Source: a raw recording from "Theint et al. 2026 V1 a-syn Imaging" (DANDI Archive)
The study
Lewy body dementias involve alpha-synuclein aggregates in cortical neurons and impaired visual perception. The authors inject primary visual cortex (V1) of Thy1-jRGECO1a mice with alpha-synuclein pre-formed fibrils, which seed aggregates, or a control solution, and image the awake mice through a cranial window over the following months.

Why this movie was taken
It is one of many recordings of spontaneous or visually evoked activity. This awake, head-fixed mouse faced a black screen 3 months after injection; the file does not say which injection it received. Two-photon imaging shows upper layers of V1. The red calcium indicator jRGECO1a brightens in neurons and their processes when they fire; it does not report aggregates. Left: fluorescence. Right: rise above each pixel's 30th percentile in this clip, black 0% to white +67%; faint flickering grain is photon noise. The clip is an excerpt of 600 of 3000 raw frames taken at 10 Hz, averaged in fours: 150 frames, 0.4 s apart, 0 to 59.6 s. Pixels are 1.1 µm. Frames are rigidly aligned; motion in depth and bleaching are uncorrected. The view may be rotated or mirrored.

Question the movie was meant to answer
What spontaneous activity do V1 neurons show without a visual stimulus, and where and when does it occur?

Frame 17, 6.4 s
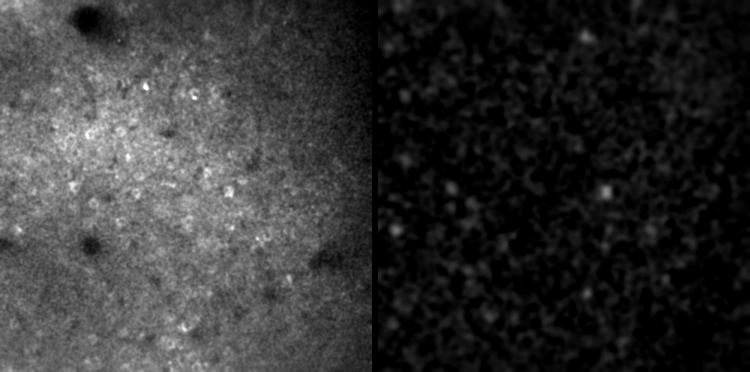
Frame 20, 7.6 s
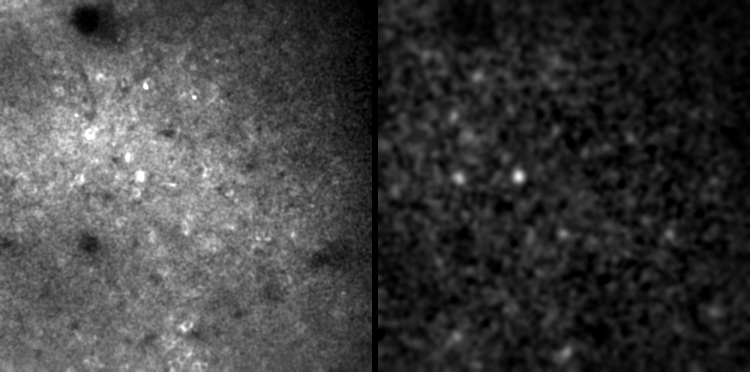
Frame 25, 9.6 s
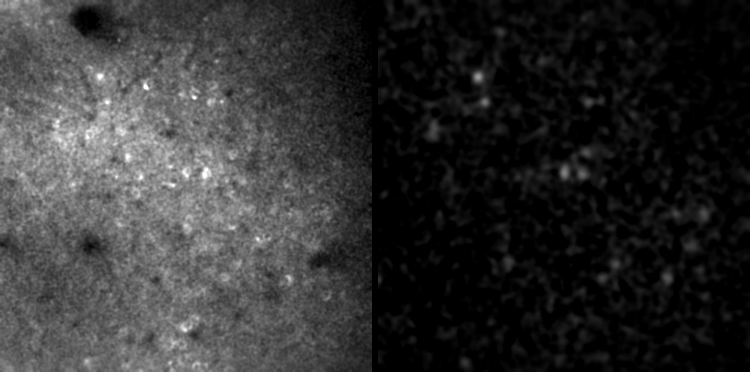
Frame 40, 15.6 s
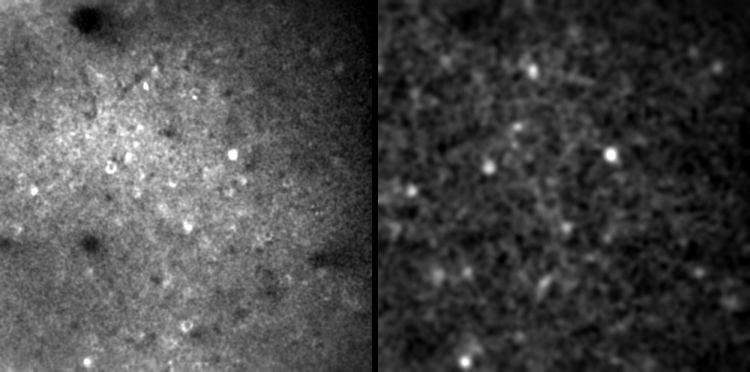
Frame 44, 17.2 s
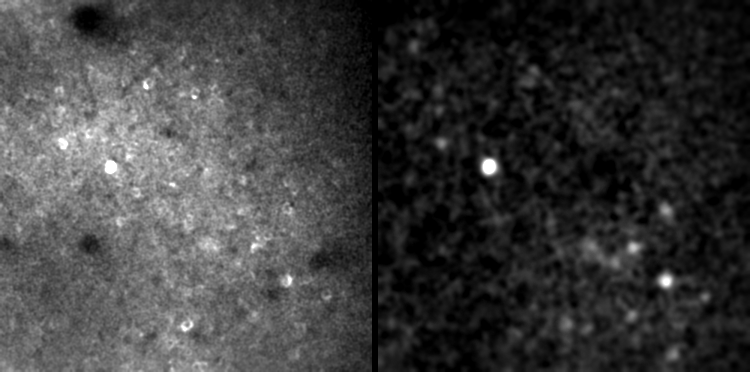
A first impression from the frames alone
A 'soloist' neuron that fires mainly in the troughs between shared episodes. A soma at what looks like one fixed position is the main or only clear response in several quiet frames: 6.4 s (weak from 6.0 to 6.8 s), 10.0 s (weak), 28.8 s (weak, nearly alone) and 46.4 to 46.8 s, when it peaks over an almost silent field. It is also faint at 15.2 s, just before the broad 15.6 s rise. It does not stand out at the broad peaks at 8.4, 15.6, 26.0 or 32.0 s, when cells just above it lead. The notes describe these events separately and do not link them as one cell. Population-decoupled 'soloist' neurons are known in cortex; a preference for troughs would go further and might reflect inhibition by whatever drives the shared episodes. That mechanism is inference. Weak responses are also easier to see when the background is dark, so the bias needs measuring.

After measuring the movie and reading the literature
A busy brain cell out of step with neighbours
In one minute of recording from a mouse's visual cortex, one very active cell body out of about 100 did not join the shared flares of the others, and may have fired slightly more often when the field was dim.

Two tests that the claim needs could not be run: the full 3000 raw frames, and the same cell in a second recording. One test came out partly against it: the trough preference, unlike the decoupling, depends on how neuropil is subtracted.

Most active cells in this field brighten together: 100 of 102 have positive population coupling at a=0.5, and 98 of 102 at a=0.65. The reader picked out one that does not. Its flashes come from one disc about 11 µm wide with a stable centroid, and with moderate neuropil subtraction it has more events than any other active soma (16, median 6).

That it is out of step is robust. It ranks lowest or second lowest at all five neuropil coefficients, in both halves of the clip, after detrending and without its largest burst. Neighbours within 70 px are all positively coupled.

That it prefers troughs is less secure. Its coupling runs from +0.01 with no subtraction to -0.26 at a=0.8, and onsets exceed an even split in the dim third only at a>=0.65 (10 of 16, p 0.016). The dimmest fifth of frames is not its most active. Independence among 102 cells would often give a second-lowest value like this (p 0.27). On the other side, pasting its activity at random times onto nearby neuropil gives higher correlations at every coefficient tested (p 0.035 to 0.004), and peaks the reader never cited still fall in dim frames.

Visibility against a dark background is not the cause: weak injected events were detected more often in bright frames. Lateral motion does not track the trace; motion in depth was only tested indirectly.

The data are one optical plane, so projection is not an issue. Four-frame averaging and alignment treat all cells alike and cannot single one out; the trace came from the left panel, so the right panel's baseline did not enter. The excerpt could mislead: 60 s of 300 s is short enough for chance to favour troughs.

A distant soma at (28, 21) is similar and weakly co-active. In five other movies, 0 of 536 active cells reached p<0.01 in this direction.

Seen: one decoupled soma with a possible trough preference. Untested: inhibition by the episodes' driver, a competing ensemble, behavioural state, cell type and any link to fibrils. Negative coupling is already described in rat motor cortex (PMC6450901), and uncoupled cells in mouse V1 (PMC6557841); the source paper could not be opened. What remains is one instance of a known kind.

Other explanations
1. Independent firing that happened to miss peaks, about 45%. For: second-lowest p 0.27, onset counts at low a. Against: injection and held-out tests.
2. Neuropil over-subtraction making the sign negative, about 35% as the account of the sign (overlaps with 1). For: coupling moves from +0.01 to -0.26 as a rises. Against: the injection null carries the same subtraction, and a=0 still gives p 0.035. It cannot explain the low rank, since the target is lowest at a=0.
3. Dark-background visibility, about 5%. Against: injected events of 8, 12, 16 and 20% were detected more often in bright thirds (for example 0.35/0.44/0.60 at 16%); at 28% detection was at ceiling and uninformative, and false alarms rose with brightness.
4. Motion, about 5%. For: motion in depth is uncorrected; template similarity falls with brightness (r -0.59). Against: xy shifts stay within 0.45 px and correlate -0.01 and -0.04 with the trace; template similarity correlates only 0.15; the correlation map shows no other structure above 0.35.
5. Two cells overlapping, under 5%: stable centroid, one footprint.
6. Inhibition by the episodes' driver, a competing ensemble, or a quiet-state preference: untested; needs behaviour, cell identity or perturbation. A distant soma at (28, 21) has coupling -0.31 at a=0.7 and r 0.24 with the target (p 0.036); it was found by searching the same clip.
7. Alpha-synuclein effect: untestable, injection unknown.

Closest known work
Nearest: PMC6450901 (passages opened). Rat motor cortex units: coupling mostly positive, but "for some neurons population coupling was negative (anticorrelated)", with stable values across recording halves. Same phenomenon; differs in species, area and method.
PMC6557841 (passages opened): awake mouse V1 L2/3 calcium imaging; 2% of pyramidal and 42% of SST cells uncorrelated with active neighbours of their own type. Same area and method; uncorrelated rather than opposed.
PMC13171287 (passages opened): macaque V1/V4 soloists and ON-OFF periods; differs in species and task.
PMC7224697 (passages opened): model and mouse data on coupling and plasticity; credits Okun et al. 2015 for soloists, a paper the search did not return.
PMC8643497 (passages opened): fibril-seeded mice, S1, raised pairwise correlation during whisking; no opposed single cells in the passages read.
PMC12118951 (abstract only): opposite sleep-stage preferences.
Left as new: only this instance, a decoupled soma that is also the most event-rich in its field.

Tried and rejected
Finding the cell in the other two movies of this mouse: the match locked only onto the large vessel, and with vessels masked gave edge offsets. A lead over field brightness by 1.6-2.0 s (r up to 0.27) was not significant (p 0.058). My first injection test (28% events) was at ceiling, so weaker events were run. Saturation: 0.05% of left-panel pixels. A test over all 3000 raw frames could not be run.

